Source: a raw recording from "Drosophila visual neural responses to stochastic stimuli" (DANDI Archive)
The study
The authors image motion-detection neurons in the optic lobe of living fruit flies viewing visual stimuli. They alter ion channel expression in single cell types to ask how the timing of inputs to the direction-selective T4 and T5 cells relates to speed tuning. T4 receives excitation from Mi1 and Tm3 and inhibition from Mi4 and CT1.

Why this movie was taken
It is one of many recordings of Mi1 activity, from manipulated flies and from controls. This female expresses a dominant-negative eag potassium channel in Mi1. One panel shows two-photon fluorescence (930 nm excitation) of GCaMP6f in Mi1, brighter when calcium rises. The clip is an excerpt (raw frames 7585-8364 of 10105), 59.69 s long, 195 frames. Four raw frames are averaged per frame, about 0.31 s each, so faster changes are blurred. Times assume 13 Hz; a header says 3 Hz, taken to be an error. Stored frames appear already motion-corrected, which can leave black margins and jumps. Smoothing 1 px, fixed contrast, gamma 0.9, enlarged 2x; no bleaching correction. Scale, orientation and the stimulus during the clip are not recorded. Horizontal stripes or uniform flicker are probably stray stimulus light. The clip was not chosen for its content and may be uneventful.

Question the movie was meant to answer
Does Mi1 fluorescence change during the clip, and if so where, when and how fast?

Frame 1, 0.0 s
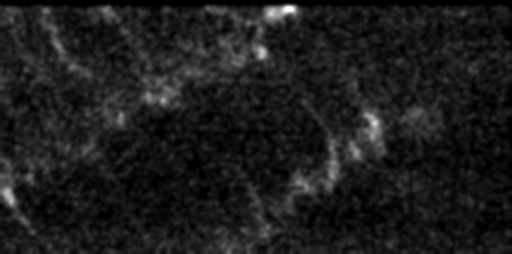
Mi1 neurons are columnar cells of the medulla, roughly one for each point in visual space. Other work shows that each relays lamina input, mainly from L1, through arbors in layers M1, M5 and M9-10. Mi1 depolarizes when light increases and hyperpolarizes when it decreases (PMC6079023), and calcium entering its terminals drives release onto T4 dendrites in M10. Because T4 compares inputs with different delays, Mi1's response time should influence speed tuning. Eag is a voltage-gated potassium channel, and the dominant-negative form should reduce the outward current that helps repolarize Mi1, possibly altering how its responses rise and decay. GCaMP6f reports the resulting calcium, filtered by the sensor's own kinetics.

Here Mi1 arbors appear as two patchy bands of bright varicosities separated by a dark zone, with thin neurites entering that zone. A faint, rounded patch beyond one band is probably an out-of-focus cell body, and thicker neurites meet the other band from the side away from it. A control Mi1 recording shows the same order with clear cell bodies, so the bands are probably M1, on the cell-body side, and M5. The M9-10 terminals onto T4 would then lie outside the field. Most processes are dim and a few varicosities are bright, which may reflect resting calcium, sensor level or how much membrane lies in the focal plane. One frame cannot separate these, so whether any column is active remains open.

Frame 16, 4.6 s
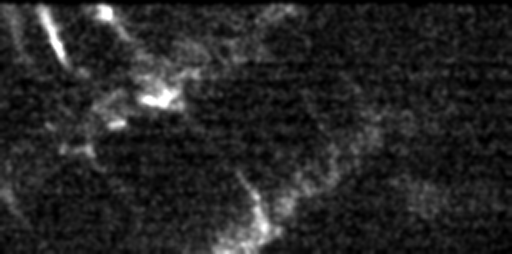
Mi1 columns probably follow the stimulus light, first together and then, from about 4.3 s, as separate groups. Processes in both layers brighten at 1.8 s and lose that gain by 2.8 s; by 3.4-3.7 s nearly all are at their dimmest. Stray light in the empty background is raised at 1.8-2.2 s and lowest at 3.4 s, so the shared rise and fall fit a graded response to brightening and dimming.

At 4.3 s both layers recover together just as fine stripes of stray light appear, which suggests that the stimulus has changed. By 4.6 s one cluster of varicosities, the neurites leading toward that band and a neurite entering the opposite band are brighter still, while varicosities farther along both bands are already fading. The cluster and the latter neurite roughly line up across the dark zone, so they may belong to one column depolarizing in both arbor layers.

Stray light cannot make some columns rise as others fall. A shift in depth could, but many processes keep their positions, so local calcium change is the favoured reading. Without the stimulus trace or a control fly, this rise cannot be attributed to reduced Eag current.

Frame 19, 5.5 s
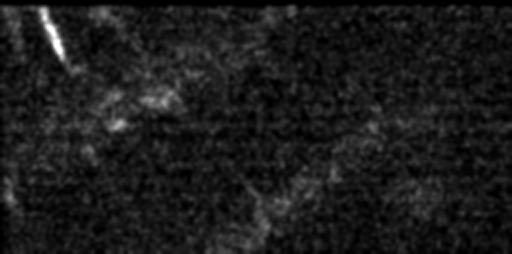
The Mi1 column that lit up at 4.6 s is probably returning toward rest, with calcium being cleared as its depolarization ends. Its varicosity cluster loses much of its brightness by 4.9 s, fades further by 5.2 s and then levels off. The neurite entering the opposite band and the thinner neurite leading toward the cluster fade over the same time, which strengthens the idea that these parts share one event, though it does not prove they are one cell.

The thicker neurite beside them stays bright throughout, so I would now assign it to a different Mi1 cell, with sustained calcium or simply more sensor. Its persistence argues against a general loss of light, but a local depth shift remains possible.

A fall over roughly half a second is close to what GCaMP6f's own decay allows, so the membrane may have repolarized sooner. Whether reduced Eag current prolongs that repolarization cannot be judged from this single decay.

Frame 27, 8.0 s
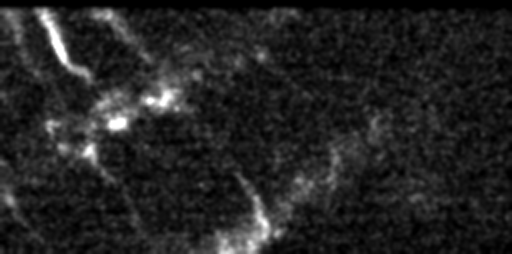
Mi1 columns near the thick neurite probably lose and regain calcium together, as if their excitatory drive paused and returned while the striped stimulus light continued. The thick neurite, its neighbours and both arbor bands fade sharply by 5.8 s and remain faint at 6.5 s. They partly recover by 6.8 s. By 7.7-8.0 s the thick neurite, the varicosity clusters beside it and a far-layer arbor facing them are brighter than at 5.5 s, with fine neurites visible in the dark zone. Arbors farther along both layers stay weak, so the renewed drive favours one group of columns.

The thick neurite loses more than half of its signal above background in about 0.3 s. In another clip of this fly, Mi1 responses to full-field flashes can fall as fast, so the abruptness alone does not require movement. The average background light changes little through these swings, so stray light does not explain them. The bent tip and different varicosities stand out between 7.7 and 8.0 s, and a depth shift may add to the change.

Flashes or flicker faster than the frames could produce such swings, but the stimulus is not recorded. Neither phase can be used to time Mi1's response or judge Eag's role.

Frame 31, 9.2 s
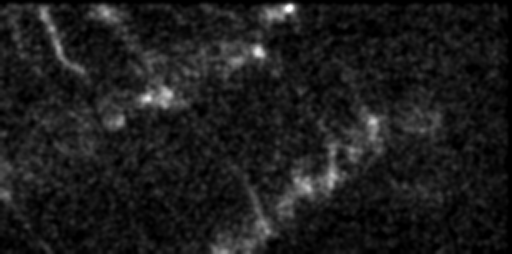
Mi1 activity probably passes from one group of columns to another as the stimulus changes: arbors toward the thick neurite's end of both layers dim while those toward the other end brighten. The striped stray light that began at 4.3 s fades out between 8.6 and 9.2 s, just as the balance shifts. Because Mi1 columns map visual space, two stimuli that differ across the visual field could do this.

The thick neurite and its nearby varicosities hold their signal until 8.3 s, then fade through 8.6 and 8.9 s, a pace compatible with calcium clearance reported by GCaMP6f. The neurite keeps its bent course as it dims. Farther along, two varicosities in the same band and several arbors in the opposite band become clearly brighter at 9.2 s, which argues against a uniform loss of light.

The shifting image border shows that the brain also moved at 8.6 s, so a tilt could bring one end into focus as the other leaves, although the match with the change of stimulus favours calcium. Varicosities at the outer edge of the thick-neurite group nearly vanish, as either cause could produce. Eag's contribution remains untested.

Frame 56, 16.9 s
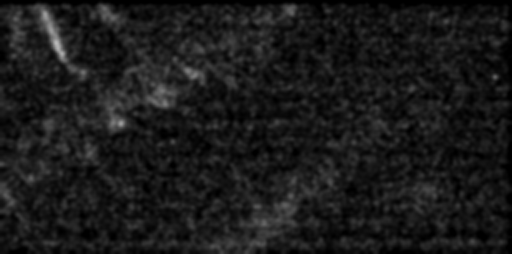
Mi1 columns toward the end opposite the thick neurite probably hold raised calcium for about 5 s and then lose their drive when the stimulus changes. Their varicosities brighten by 10.5 s in both layers, peak near 11.4 s and are strong again at 13.5 s, with brief dips between. The largest rises, at 10.5 and 13.5 s, coincide with brighter stray light, as expected of cells that depolarize to light increments. The thick neurite's columns stay at a lower level meanwhile, which supports the handover seen at 9.2 s.

Stripes return to the background at 14.2 s, and in that frame both bands dim. The far layer is faint and diffuse by 15.7 s. The thick neurite and its near-layer clusters recover by 16.3-16.6 s, so one group of columns falls nearly silent while the other resumes. Stripes have now begun at 4.3 and 14.2 s and ended near 9.2 s, each time with a handover between the groups, which suggests a stimulus alternating about every 5 s.

The brain moved at 12.6 s, more than a second before the far layer dimmed, so that movement does not explain the loss. Some defocus may still blur the faint band. The decline follows removal of drive of unknown size, so it cannot measure Mi1 repolarization or Eag's effect.

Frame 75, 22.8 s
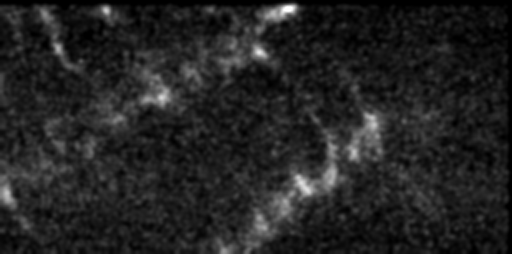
Mi1 columns opposite the thick neurite probably regain their drive at 19.4 s, when the stimulus switches again. Until then the thick neurite's group leads, with a pulse in the neurite and the large near-layer cluster at 18.2-18.5 s, while the far layer stays diffuse. Stripes leave the background by 19.1 s. Within the next frame the near layer's end varicosity doubles and the outermost far-layer arbors brighten, and the thick neurite fades by 20.0 s. A varicosity at the near layer's other extremity, beyond the thick neurite's columns, rises in the same frame. A simple tilt would not raise both extremities while lowering the middle, so calcium is the better reading.

Both layers dim at 21.8 s when stray light drops sharply, and brighten at 22.8 s, just after the light returns. Several varicosities keep their positions, and the thick neurite joins, so this is probably a light-driven pulse shared by many columns, although blurring of the outermost cluster leaves focus in play.

At 21.8 s a fine neurite crosses most of the dark zone, from near a bright varicosity to the opposite arbor, probably one Mi1 linking two layers. Eag's effect remains untestable.

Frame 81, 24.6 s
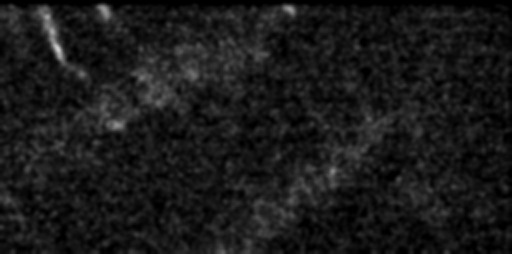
Mi1 neurons probably share a brief calcium rise at 23.7 s, and the columns opposite the thick neurite then lose their drive as the stimulus changes. After dimming at 23.4 s, the thick neurite, a neighbouring process and varicosities in both layers brighten within about 0.3 s and lose much of that signal by 24.0 s. Many varicosities keep their positions and shapes through this rise and fall, as expected if visual brightening briefly depolarized many columns. The rise is uneven: the outermost cluster in the far layer gains little, so the drive may differ between columns.

Stripes reappear in the background between 24.0 and 24.3 s. By 24.6 s the far layer and the near layer's end varicosity have nearly faded, whereas the thick neurite is sharp and has recovered slightly. The same handover followed the arrival of stripes near 14.2 s, which favours a change of visual drive over chance movement, although the brain did shift a little at 24.6 s.

The fall at 24.0 s is compatible with GCaMP6f decay, but the stimulus may have cut it short or prolonged it, so it cannot measure repolarization under reduced Eag current.

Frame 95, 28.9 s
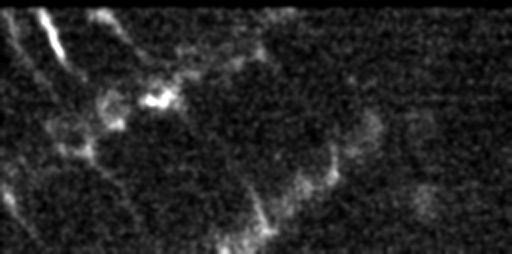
Mi1 columns near the thick neurite probably take over while the striped stimulus lasts, raising calcium in several pulses. Two varicosity clusters near the thick neurite reappear at 25.2 s, dim at 25.5 s and then climb, while the near layer's end varicosity and the outermost far-layer arbors stay weak.

The larger cluster and a far-layer arbor vary together: strong at 26.8 s, falling through 27.4 s to a low near 28.0 s, recovering by 28.3 s and bright at 28.9 s. A faint neurite crosses the dark zone between them, so they probably belong to one Mi1 column depolarizing repeatedly in both layers. The neighbouring small varicosity dips somewhat less and stays below its 26.8 s level. The thick neurite stays bright until 27.4 s, then dims around 27.7-28.0 s before returning, so the trough is shared but its size differs between columns, as column-specific drive would allow.

The average background light barely changes, so any driving flicker must be local or faster than the frames. The larger cluster flattens at 27.4 s and additional neurites are clear by 28.9 s, so small depth shifts may contribute. These swings cannot time repolarization under reduced Eag current.

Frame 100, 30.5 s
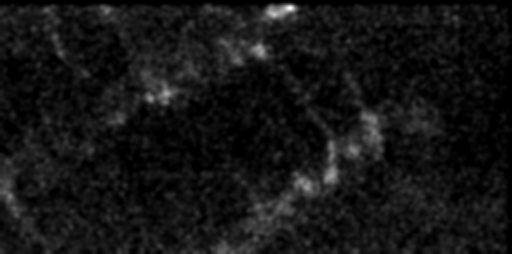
Mi1 columns hand over once more: those near the thick neurite lose drive, and those toward the opposite end gain it in a sharp rise at 29.8 s. The thick neurite and the large near-layer cluster fade through 29.2 and 29.5 s, while arbors toward the other end hold their level. Stripes leave the background by 29.2 s, so the stimulus has probably changed. At 29.8 s both layers brighten within about 0.3 s, most strongly at the near layer's end, which nearly doubles, and many varicosities keep their positions.

The large cluster and thick neurite do not regain their 28.9 s strength, whereas arbors toward the opposite end of both layers exceed theirs. Fine neurites appear beside those arbors, as they would if whole Mi1 cells in these columns gained calcium. One, clearest at 30.2 s, runs from the far-layer arbor across the dark zone toward a bright near-layer varicosity, probably a single Mi1 linking its two layers.

Signal then declines through 30.2 and 30.5 s as stray light falls by about half, so Mi1 is probably following a dimming of the stimulus. The fall is compatible with GCaMP6f decay, but without the exact stimulus it cannot measure repolarization under reduced Eag current.

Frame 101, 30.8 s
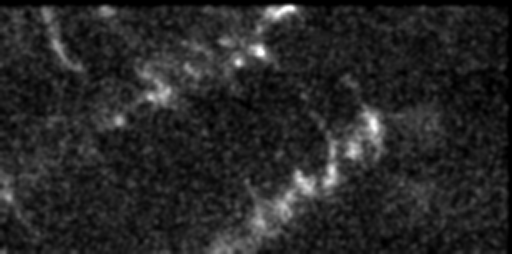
Mi1 columns probably share a fresh calcium rise driven by a brightening of the stimulus. Within about 0.3 s the far-layer arbors brighten along most of their length, including the outermost cluster, and so do the near-layer varicosities, the large cluster and the thick neurite. Stray light in the background more than doubles in the same frame after falling through the two before it. The arbors gain much more than the background does, so added light alone does not explain them. Such a rise is fast enough for GCaMP6f, and a fall and return of light is what Mi1 should follow in many columns at once.

The change is not uniform. The outermost far-layer cluster and the thick neurite grow most relative to their 30.5 s level, the near layer's end varicosity least because it was still bright. The neurite I suggested links the two layers becomes less distinct across the dark zone, partly against the brighter background. Small near-layer varicosities turn from diffuse to compact, so a small depth shift may contribute.

The rise is complete within one frame, so its true onset may be faster. Eag's effect remains untestable without the stimulus and a control.

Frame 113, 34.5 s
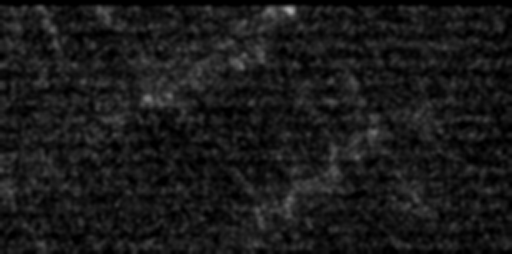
Mi1 calcium probably falls in most columns in two steps, first with dimmer light and then with a change of stimulus. Until 33.2 s both layers stay fairly bright, apart from a dip at 31.4 s when stray light is low. Stray light peaks at 33.2 s and drops at 33.5 s, and the thick neurite, near-layer varicosities and outermost far-layer arbors weaken in that frame. After a partial recovery in the far layer, stripes return at 34.2 s and nearly everything is faint by 34.5 s, including the varicosity at the near layer's end. No sharp thick neurite survives, so its group of columns has not yet answered the new stimulus. Stray light only adds signal and cannot mimic this loss. A decline over roughly 1.3 s is within GCaMP6f's reach, but the stimulus changed during it and the remaining far-layer arbor has a new outline, so the fall cannot time repolarization under reduced Eag current.

At 32.0 s the fine neurite runs almost unbroken from a near-layer varicosity across the dark zone to a far-layer arbor, strengthening the idea that one Mi1 links the layers. Its visibility varies differently from its arbor's brightness, as small depth shifts would produce.

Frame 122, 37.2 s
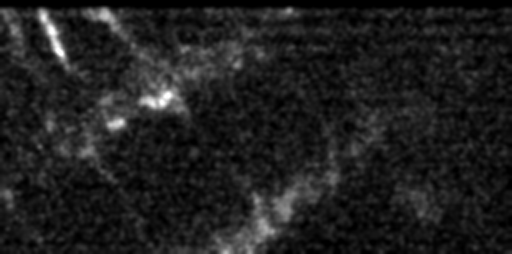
Mi1 columns toward the thick neurite's end take over again under the striped stimulus, and probably share a strong calcium rise at 37.2 s. By 35.1 s the thick neurite is bright and sharp while both layers stay weak. It flickers through a small shared pulse at 36.0 s and a dip at 36.6 s. This is the fourth time the thick neurite's columns have gained on the rest after stripes appeared, here at 34.2 s, so a repeating stimulus explains the exchange better than chance movement.

Between 36.9 and 37.2 s the large near-layer cluster nearly doubles and its small neighbour also gains, almost in place, along with the thick neurite, the process leading toward the cluster and the part of the far layer facing it. The opposite end of the near layer and the outermost far-layer arbors stay weak, so the drive is confined to one group of columns. The average background light hardly changes, which suggests a local stimulus or flicker faster than the frames.

The cluster also sharpens and a fine neurite emerges into the dark zone; more calcium would reveal both, though better focus may contribute. The rise takes no more than one frame, so it cannot time Mi1's response or reveal Eag's effect.

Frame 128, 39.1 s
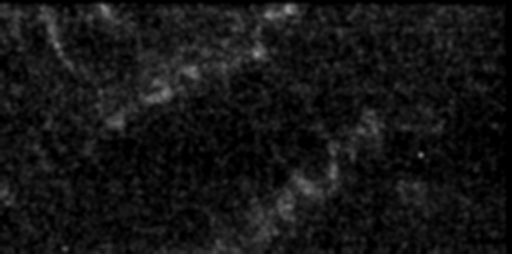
Mi1 columns near the thick neurite probably hold raised calcium until about 38.2 s, then lose their drive shortly before the stimulus changes. The large cluster and its small neighbour stay bright almost in place and peak at 38.2 s together with the far-layer arbor and its neurite, as they would under sustained or repeated visual drive. A faint trace between the cluster and that neurite at 38.2 s supports the idea that one Mi1 links them. The image border shows a small brain movement at 37.8 s without any dimming of these columns, which weakens movement as an explanation for what follows.

Both layers begin to dim at 38.5 s, then nearly everything fades within about 0.3 s while stripes are still present. The large cluster loses well over half of its remaining signal above background, a pace that Mi1 flash responses in another clip of this fly also reach, so falling calcium could account for it. By 39.1 s the stripes are gone and stray light is low. Varicosities farther along the near layer regain outlines while the cluster stays weak, as the other group of columns did at earlier changes of stimulus. Without knowing when the drive ended, the fall cannot time repolarization under reduced Eag current.

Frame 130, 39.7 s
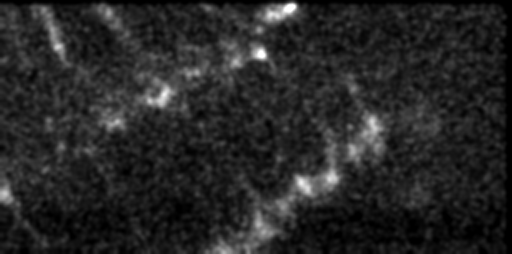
Mi1 columns opposite the thick neurite regain their drive as the new stimulus begins, and a brightening then adds a rise shared by most columns. The far-layer arbors and the varicosity at the near layer's end brighten by 39.4 s, just after the stripes vanish. By 39.7 s the signal is much stronger in most arbors, the thick neurite and its neighbouring process. Several varicosities stay nearly in place during this last step, and widespread visual brightening could depolarize many columns this quickly. The outermost far-layer cluster more than doubles from 39.1 to 39.7 s, unlike at 23.7 s, so its column can brighten along with the rest.

Stray light in the background nearly doubles over the same 0.6 s. The arbors gain far more than the background, so the light is better read as the stimulus driving Mi1 than as an artefact. A fine neurite reaching from a far-layer arbor into the dark zone at 39.4 s is largely lost by 39.7 s, while another emerges from the outermost cluster, so small depth shifts probably contribute too.

This rise spans two frames and its exact stimulus is unknown, so it cannot time Mi1's response under reduced Eag current.

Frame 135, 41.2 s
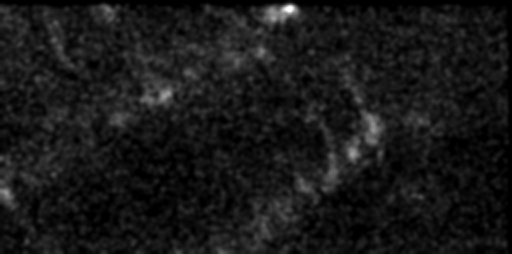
Mi1 calcium probably declines in many columns through 40.9 s and more sharply by 41.2 s, as a loss of shared excitatory drive would cause. Varicosities in both layers weaken unevenly from 40.3 s, then many far-layer arbors lose a third or more of their signal within about 0.3 s. The outermost far-layer clusters and their neurites dim almost in place with recognizable shapes, which suits falling calcium. The near layer's end varicosity stays bright, so the loss is unequal among columns that have been strong together since 39.7 s; unequal visual drive or a slight depth shift could do this. The last step is no quicker than the flash responses of this fly's Mi1 in another clip, but with the stimulus unknown it cannot time repolarization under reduced Eag current.

At 40.0 s two roughly parallel neurites are unusually clear, probably neighbouring columns. One runs nearly unbroken from the far layer to a small bright near-layer varicosity, repeating the 32.0 s link. It enters the far layer at a different arbor from the neurite traced toward the large cluster at 38.2 s, so the two traces probably mark separate Mi1 cells.

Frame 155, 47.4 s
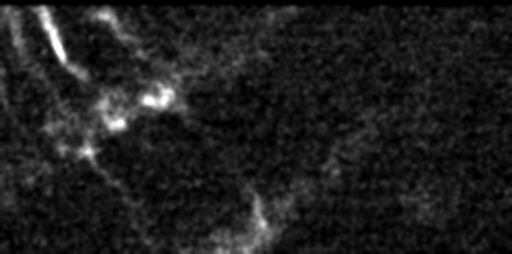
Mi1 columns opposite the thick neurite stay active until 44.0 s, and the thick neurite's columns then take over as the stimulus changes. The first group recovers from its 41.2 s dip within a frame and fluctuates through 44.0 s, with its end varicosity and outermost far-layer arbors bright and the thick neurite weak. Stripes return at 44.3 s. By 44.6 s the end varicosity has lost much of its signal and the outermost far-layer arbors about half of theirs, and by 45.2 s the thick neurite and two near-layer clusters lead. The exchange again follows the arrival of stripes, about 10 s after the last, so alternating visual drive explains it better than repeated tilting, and the same holds for the decline at 41.2 s.

The cluster and its small neighbour then brighten in pulses, at 46.5 s and again at 47.1-47.4 s after a clear dip at 46.8 s, together with the thick neurite. Pulses of local visual drive could cause this. A star-shaped varicosity and a fine neurite crossing into the dark zone appear at 47.1 s and persist at 47.4 s, either because their column joins late or because focus improves slightly. That neurite probably belongs to another Mi1 reaching toward the far layer. The pulses cannot reveal Eag's effect on Mi1 timing.

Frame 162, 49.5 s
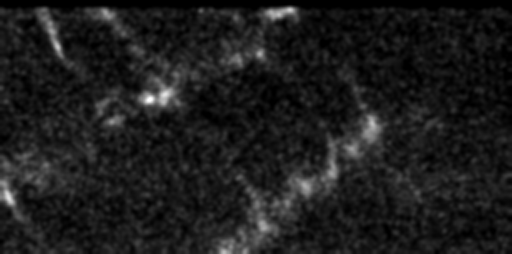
Mi1 columns near the thick neurite share another calcium pulse at 48.9 s, then yield to the columns at the opposite end when the stimulus changes. Both near-layer clusters, the thick neurite and its neighbouring process dim abruptly at 47.7 s. Stripes mark the stimulus then, and stray light would add background rather than darken arbors. After a partial recovery and another dip at 48.6 s, these processes brighten together within about 0.3 s, nearly in place, as visual brightening could cause. Only the cluster nearer the layer's end regains most of its strength; the star-shaped varicosity and its neurite do not return, so their column may have received less drive, or depth may have changed.

Stripes are gone by 49.2 s. By 49.5 s the thick neurite fades while the near layer's end varicosity and outermost far-layer arbors brighten and their neurites enter the dark zone. A varicosity at the near layer's other extremity brightens too, which a simple tilt would not explain. This is the fifth such handover at the loss of stripes, at intervals of about 10 s.

Neither the dips nor the rebound can isolate Mi1 repolarization or Eag's effect while the stimulus remains unknown.

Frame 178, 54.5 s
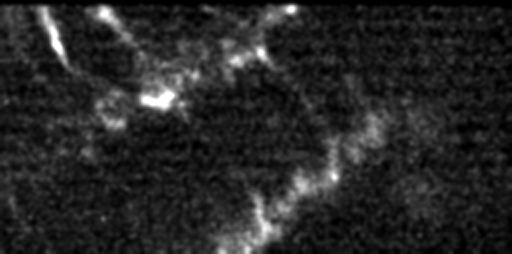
Mi1 columns throughout the field raise calcium together at 50.5, 51.1 and 54.5 s, while the balance between groups follows the stimulus. The first two rises brighten both layers, the thick neurite and its neighbouring process nearly in place, as widespread visual brightening could cause. Stray light then falls to about half at 51.4-51.7 s, and the near-layer clusters and thick neurite fade. The outermost far-layer arbor and its neurites stay distinct through 52.0 s, because their columns have been the more active since the stripes left at 49.2 s. Most processes dim again by 53.5-53.8 s as stray light drops, and only the near layer's end varicosity remains bright.

Stripes return at 54.2 s, and by 54.5 s most of both layers is bright, as when stripes first appeared at 4.3 s. The large cluster is far brighter than at 49.5 s, and its small neighbour regains a ring-like outline hinted at then. Similar shapes suggest a similar depth there, making added calcium plausible, although the outermost far-layer arbor stays diffuse. The stripes are too weak to explain the cluster. A fine neurite leaving a near-layer varicosity toward the far-layer arbor again supports one Mi1 linking both layers. Eag's effect on timing remains untestable.

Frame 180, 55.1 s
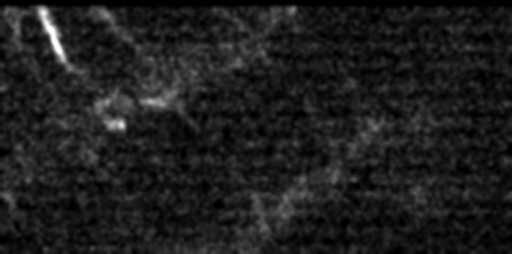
Mi1 columns part company after their shared rise at 54.5 s: those opposite the thick neurite lose calcium under the striped stimulus, while the thick neurite's own columns hold theirs. The large near-layer cluster and the opposite end of the field lose signal in two steps, much of it by 54.8 s and more by 55.1 s. Far-layer arbors and their neurites dim nearly in place, as GCaMP6f clearance after a loss of drive could produce.

The thick neurite brightens slightly at 54.8 s and is back near its 54.5 s level by 55.1 s. The lower varicosity of the small neighbouring cluster also gains signal at 54.8 s. This matches the earlier exchanges at the arrival of stripes, so column-specific visual drive is the favoured cause. The large cluster resolves into two parts and then a thin bar, with a fine neurite emerging from it into the dark zone, so a small depth shift probably contributes.

The thick neurite's thin continuation heads toward the small cluster and is clearest as both brighten, so they may belong to one Mi1. The two-step decline is compatible with sensor decay and cannot time repolarization under reduced Eag current.

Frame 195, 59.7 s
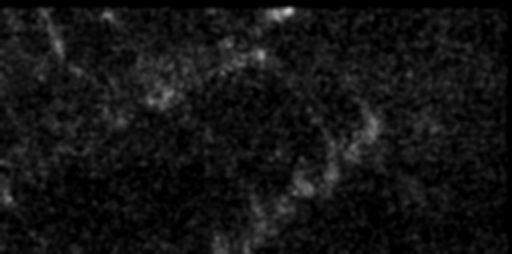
Mi1 columns near the thick neurite probably share a calcium rise at 56.0 s, a narrower group peaks at 58.5 s, and the opposite columns return once the stimulus changes. In the first, the thick neurite, its thin continuation and both near-layer clusters brighten nearly in place, then fade by 56.6 s, as brief visual brightening could cause. The small cluster's open ring sharpens too, so focus may help.

From 57.5 to 58.5 s the large cluster climbs steadily, with the process leading toward it and a far-layer arbor and its neurite, while the thick neurite and ring are weaker than at 56.0 s. At 58.5 s a fine neurite can be followed from the cluster across the dark zone to that arbor, so this is probably one Mi1 column driven in both layers.

Stripes weaken from 58.5 s and are gone by 59.1 s. At 59.4 s the near layer's end varicosity and outermost far-layer arbors brighten, and by 59.7 s most processes dim as stray light falls, the thick neurite most of all. This is the sixth handover of its kind, so Mi1 fluorescence changed repeatedly, often within 0.3 s, in step with an alternating stimulus. Its details are not recorded, which prevents timing calcium or judging Eag's role.

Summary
Mi1 neurons carry brightening signals through medulla columns to T4. In other work, light increments depolarize Mi1 (PMC6079023), calcium enters its terminals, and potassium currents help end the response. Dominant-negative Eag should weaken one such current.

Here Mi1 arbors form two bands, probably M1 on the cell-body side and M5 beside the thick neurites; the M9-10 terminals onto T4 probably lie outside the field. Two groups of columns take turns about every 5 s, through six cycles of 10 s. Columns at the end opposite the thick neurite, and a varicosity at the near layer's other extremity, are roughly two to three times brighter above background in one half-cycle; the thick neurite is about 1.7 times brighter in the other. The handovers come within about 0.6 s of the appearance or loss of striped stray light, so the groups probably respond differently to two alternating stimuli.

Faster pulses ride on this. Some are shared by most columns, as at 23.7, 30.8 and 39.7 s; others stay near the thick neurite, as at 37.2, 48.9 and 56.0 s. On average, fluorescence rises with stray light in the same frame or the next, not before it, as expected of light-driven cells.

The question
Yes. Mi1 fluorescence changes throughout the clip, in varicosities of both layers, the thick neurites and the fine neurites between layers. The slow alternation is clearest between 16.9 s, when the far layer is faint and the thick neurite sharp, and 30.8 s, when the far layer is bright. Single pulses rise within about 0.3 s, the frame interval, so their true onset could be faster; falls take from 0.3 s to over a second.

Much of this is probably calcium. Fine processes keep their positions and widths in both states, far-layer arbors change with the near-layer varicosities and neurites of their own columns, and the 10 s rhythm also appears in control recordings whose image borders do not shift. The brain did move in step with much of the cycle, and some frames show new outlines, so depth shifts add an unknown share. Without the stimulus trace, a calcium-independent marker and matched controls, neither Mi1 response timing nor the effect of reduced Eag current can be judged.

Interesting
1. Neighbouring groups of Mi1 columns alternate under one stimulus programme. They may view screen regions with different content, or one group may look beyond the screen's edge. Confidence is high for the alternation, low for the cause. Receptive-field mapping of each column against the stimulus file would test it.

2. Fine neurites link single near-layer varicosities to single far-layer arbors, clearly at 32.0, 40.0 and 58.5 s, and the two ends brighten together. M1 and M5 calcium could thus be compared within one Mi1. I am fairly confident of the links. Sparse labelling with a red structural marker, volumetric imaging and a field that includes M10 would show whether reduced Eag current changes one compartment more.

3. The brain's position shifts with the stimulus cycle, but at 12.6 and 37.8 s it moved without dimming the active columns. In other work, flies move their retinas while watching scenes, which shifts receptive fields (PMC10103069). Whether that happens here is a guess; tracking the pseudopupil during imaging would test it.

